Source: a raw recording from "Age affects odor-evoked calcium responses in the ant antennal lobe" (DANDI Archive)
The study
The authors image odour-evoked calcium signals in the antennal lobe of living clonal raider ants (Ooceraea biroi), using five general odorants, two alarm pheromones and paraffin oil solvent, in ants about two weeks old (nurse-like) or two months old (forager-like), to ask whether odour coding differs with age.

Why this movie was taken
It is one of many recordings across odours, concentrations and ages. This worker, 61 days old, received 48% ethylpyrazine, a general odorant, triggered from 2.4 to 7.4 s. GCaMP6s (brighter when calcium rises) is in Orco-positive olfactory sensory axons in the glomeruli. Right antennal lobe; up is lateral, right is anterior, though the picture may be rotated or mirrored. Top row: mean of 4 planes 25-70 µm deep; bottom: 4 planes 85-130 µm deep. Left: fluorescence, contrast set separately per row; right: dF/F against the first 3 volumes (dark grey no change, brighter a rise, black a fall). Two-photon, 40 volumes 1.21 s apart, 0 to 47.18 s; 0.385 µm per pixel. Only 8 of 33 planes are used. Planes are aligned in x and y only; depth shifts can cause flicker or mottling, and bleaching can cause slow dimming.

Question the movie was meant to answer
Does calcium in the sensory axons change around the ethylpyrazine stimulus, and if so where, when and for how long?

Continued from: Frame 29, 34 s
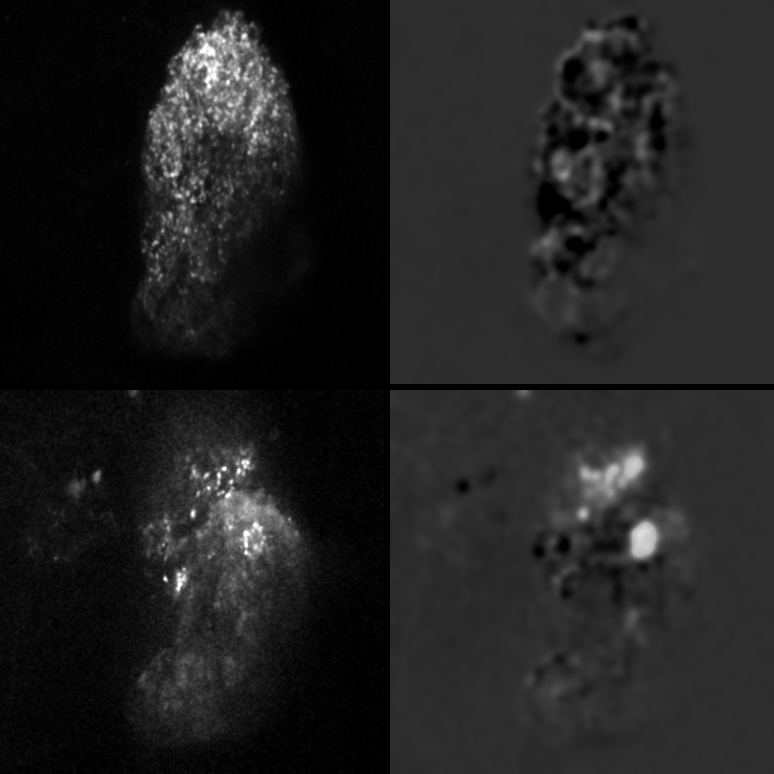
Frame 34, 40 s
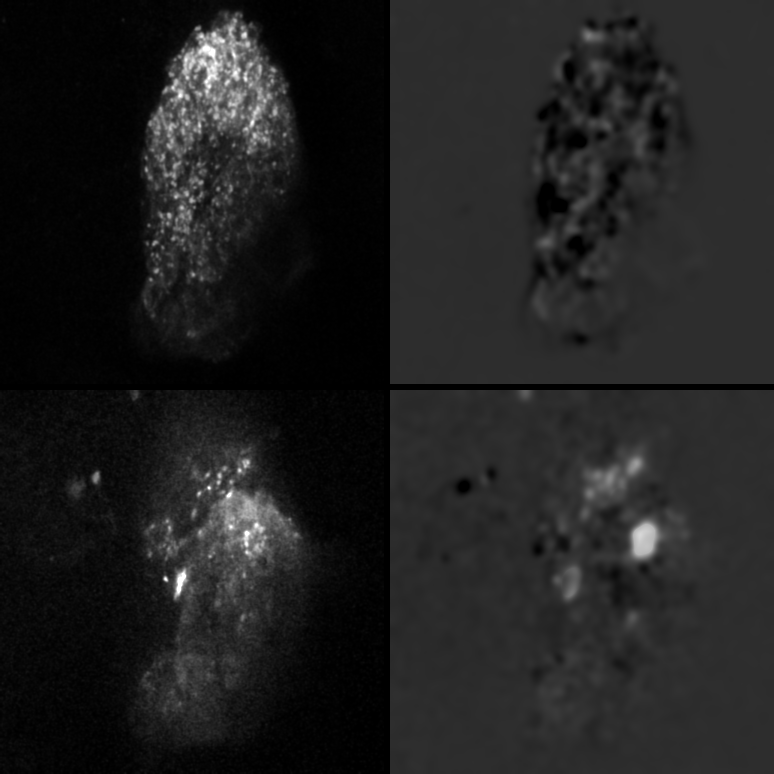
The sensory axons in the compact deep region still hold much of their raised calcium about 33 s after the trigger closed, but the signal has begun to ease. The spot keeps its place, and its rise slips from about 1.3 of baseline at 34 s to about 1.1 at 40 s. Neighbouring deep tissue does not dim with it, so bleaching explains this poorly, and the dulling at 34 s was probably the start of decay as receptor-neuron firing wanes or odour clears. At 40 s its puncta look less ring-like in the raw fluorescence, so somewhat different terminals may be in the planes, which could account for part of the change. Such a long plateau still leaves prolonged firing and lasting displacement hard to separate fully.

The end patch strengthens at 38 s, then loses brightness and puncta by 40 s. Meanwhile the bright flank cluster elongates and a faint ring-shaped rise there fills in, the shallow rings break into finer mottling, and a dark spot outside the lobe deepens. These linked changes fit axons sliding in depth; a late response at the flank cluster is less likely.

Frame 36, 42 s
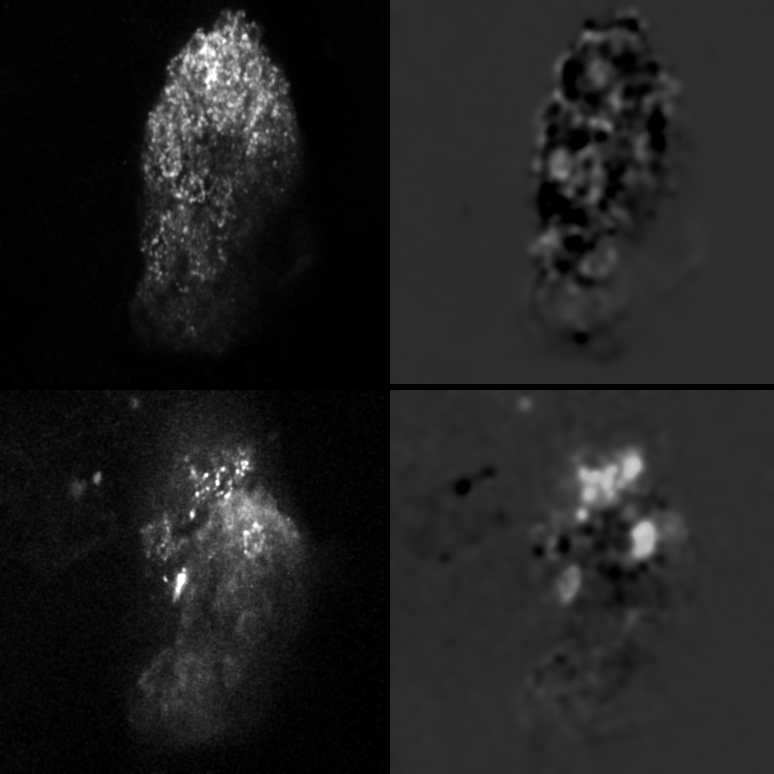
The lobe has probably jumped in depth again about 35 s after the trigger closed, and the compact deep region's calcium signal falls further, to about 0.9 of baseline above rest. After a quiet volume at 41 s, the end patch brightens abruptly at 42 s as more labelled puncta come into view. The neighbouring core darkens, and terminals in the shallow lobe rearrange into new ring-shaped rises beside dips. This is the combination seen at 6 and 16 s. Its recurrence long after ethylpyrazine ended, at uneven intervals, argues that the ant's own movements, perhaps muscle contractions, carry these axons into the sampled planes.

The compact spot stays in place but looks slightly narrower and more irregular, while its puncta form a ring again. The step down at 42 s may owe something to which terminals are sampled, but the jump at 16 s left the spot unchanged, and this fall continues one already under way. Waning receptor-neuron firing is therefore the likelier cause. The weaker flank spot has lost much of its own rise since 39 s along with the compact one, though it still stands above its surroundings, as a second glomerulus fading with the first would.

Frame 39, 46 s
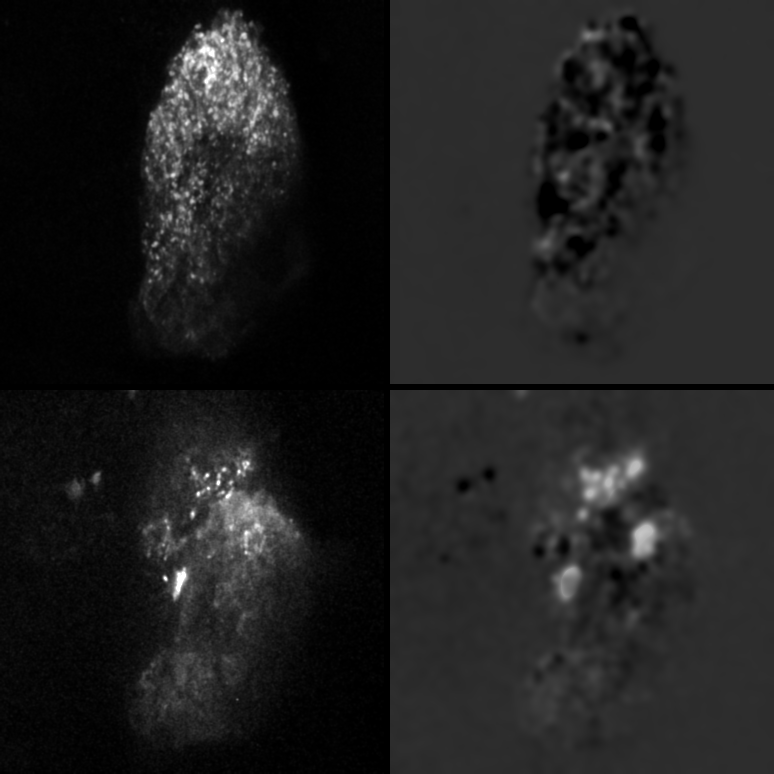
The sensory axons in the compact deep region still carry raised calcium about 39 s after the trigger closed, but the signal keeps easing. The spot's rise goes from about 0.9 of baseline at 44 s to just under 0.8 at 45 and 46 s, when it looks duller and lumpier, and by 46 s its ring of puncta is less distinct in the raw fluorescence. The decline has now continued across several tissue shifts in different directions, and nearby deep tissue stays close to its baseline, so waning receptor-neuron firing explains it better than movement or bleaching alone.

The lobe moves again between 45 and 46 s, when the shallow lobe's ring-shaped rises break into finer mottling, much as at 40 s. The end patch dims, recovers and dims again from volume to volume, too erratic for odour-driven calcium. At the bright flank cluster, the rise becomes stronger and fuller. Its brighter rim around already bright axons suggests that they have shifted or entered the planes more fully, although a late calcium rise is not excluded.

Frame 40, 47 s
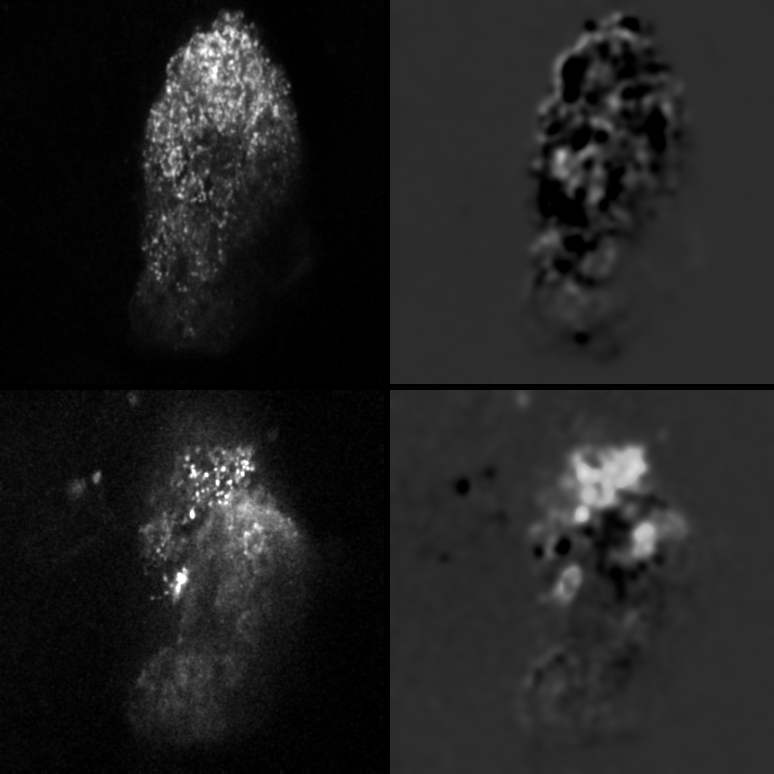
The lobe jumps in depth once more, about 40 s after the trigger closed, and the sensory axons of the compact deep region end the recording with calcium still raised but down to about half of its peak rise. The end patch fills with labelled puncta and brightens to about twice its previous rise, the neighbouring core darkens, and terminals in the shallow lobe regroup into new rings and dips: the combination seen at 6, 16 and 42 s. The flank cluster's rise weakens to a rim as new puncta appear beside it, so movement contributes there, though calcium is not excluded.

The compact spot stays in place but narrows, while the diffuse rise outside it, present on and off since about 28 s, strengthens again. Its brightness barely changes through the jump, so the narrowing adds little; the evidence for decay is the gradual fall since about 33 s.

Overall, one deep glomerulus-sized region is the best candidate for an ethylpyrazine response, starting one to two seconds after the trigger closed, peaking near 31 to 33 s and slowly declining. A weaker spot on the same flank followed a similar course and may be a second glomerulus. Lingering odour or prolonged firing could explain so slow a signal, with some contribution from displacement.

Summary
Olfactory sensory neurons carry odour signals from the antenna to glomeruli in the antennal lobe. Spikes bring calcium into their terminals, which GCaMP6s reports. At 0 to 2 s the axons were at rest, with only weak mottling. During the ethylpyrazine trigger (2.4 to 7.4 s), no rise could be separated from movement: at 6 to 7 s the end patch of the deep lobe brightened alongside scattered rises and dips, and by 8 s these had mostly collapsed.

One compact, glomerulus-sized deep region showed a trace of brightening at 8 s, rose clearly at 10 to 11 s, had doubled its fluorescence by 15 s and kept gaining to a peak of about 1.4 times baseline above rest at 31 to 33 s. It then fell gradually, to about half that rise at 47 s. A smaller spot farther along the same flank followed a similar course more weakly. The lobe meanwhile shifted repeatedly in depth, probably through the ant's movements; the end patch surged again at 16, 42 and 47 s. Shallow terminals showed persistent rings and dips but no convincing response.

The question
Yes, with limits. Calcium very probably rose in the sensory axons of one compact deep region, after the trigger rather than clearly during it. The rise began between 8 and 10 s, one to two seconds after the trigger closed, peaked at 31 to 33 s and was still present at 47 s, so it lasted at least about 38 s and its end was not recorded. A second, weaker spot probably responded too.

Holding its place and brightness through the tissue shift at 16 s favours calcium. So do the other recordings examined. In a second ethylpyrazine recording from this ant the same place rose from about 10 s, to a maximum at about 22 to 30 s, while the end patch stayed flat. A similar region responded in two other old workers given ethylpyrazine, beginning during the pulse, and a worker given an alarm pheromone showed no such focal rise. The region is not specific to ethylpyrazine, because 3-hexanone drove the same place in this ant within about 2.5 s of the trigger. No solvent recording was compared, lasting displacement could still distort the size of the rise, and responses in unsampled planes would be missed.

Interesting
1. The compact region's puncta form a ring at 21 s. In honeybees, sensory axon branches are mainly restricted to the outer regions of glomeruli (PMC4148592), so this could be one glomerulus's rind. Confidence is moderate; viewing all 33 planes with a synaptic counterstain would test it.

2. Its signal began late, climbed for over 20 s and took a further 14 s to halve. Because 3-hexanone reached the same region quickly, a generally slow odour line is unlikely; ethylpyrazine lingering at or clearing slowly from the antenna, prolonged receptor-neuron firing or altered presynaptic inhibition remain. In Drosophila, sensory axon calcium can also start only after odour offset or outlast the odour (PMC5960692). Confidence that calcium contributed is high, but low for any one cause. Odour-delivery measurements, antennal recordings, solvent trials and a calcium-insensitive second label would separate them.

3. Beyond the lobe's flank, an arc of puncta appeared at 17 s, gained a clearer trailing process by 21 s and was largely gone by 34 s, out of step with the end patch. It could be separately moving labelled axons or, less likely, a transient calcium response. Confidence in separate movement is low to moderate; depth-registered volumes with simultaneous video of the ant, plus tracing of the process, would test it.

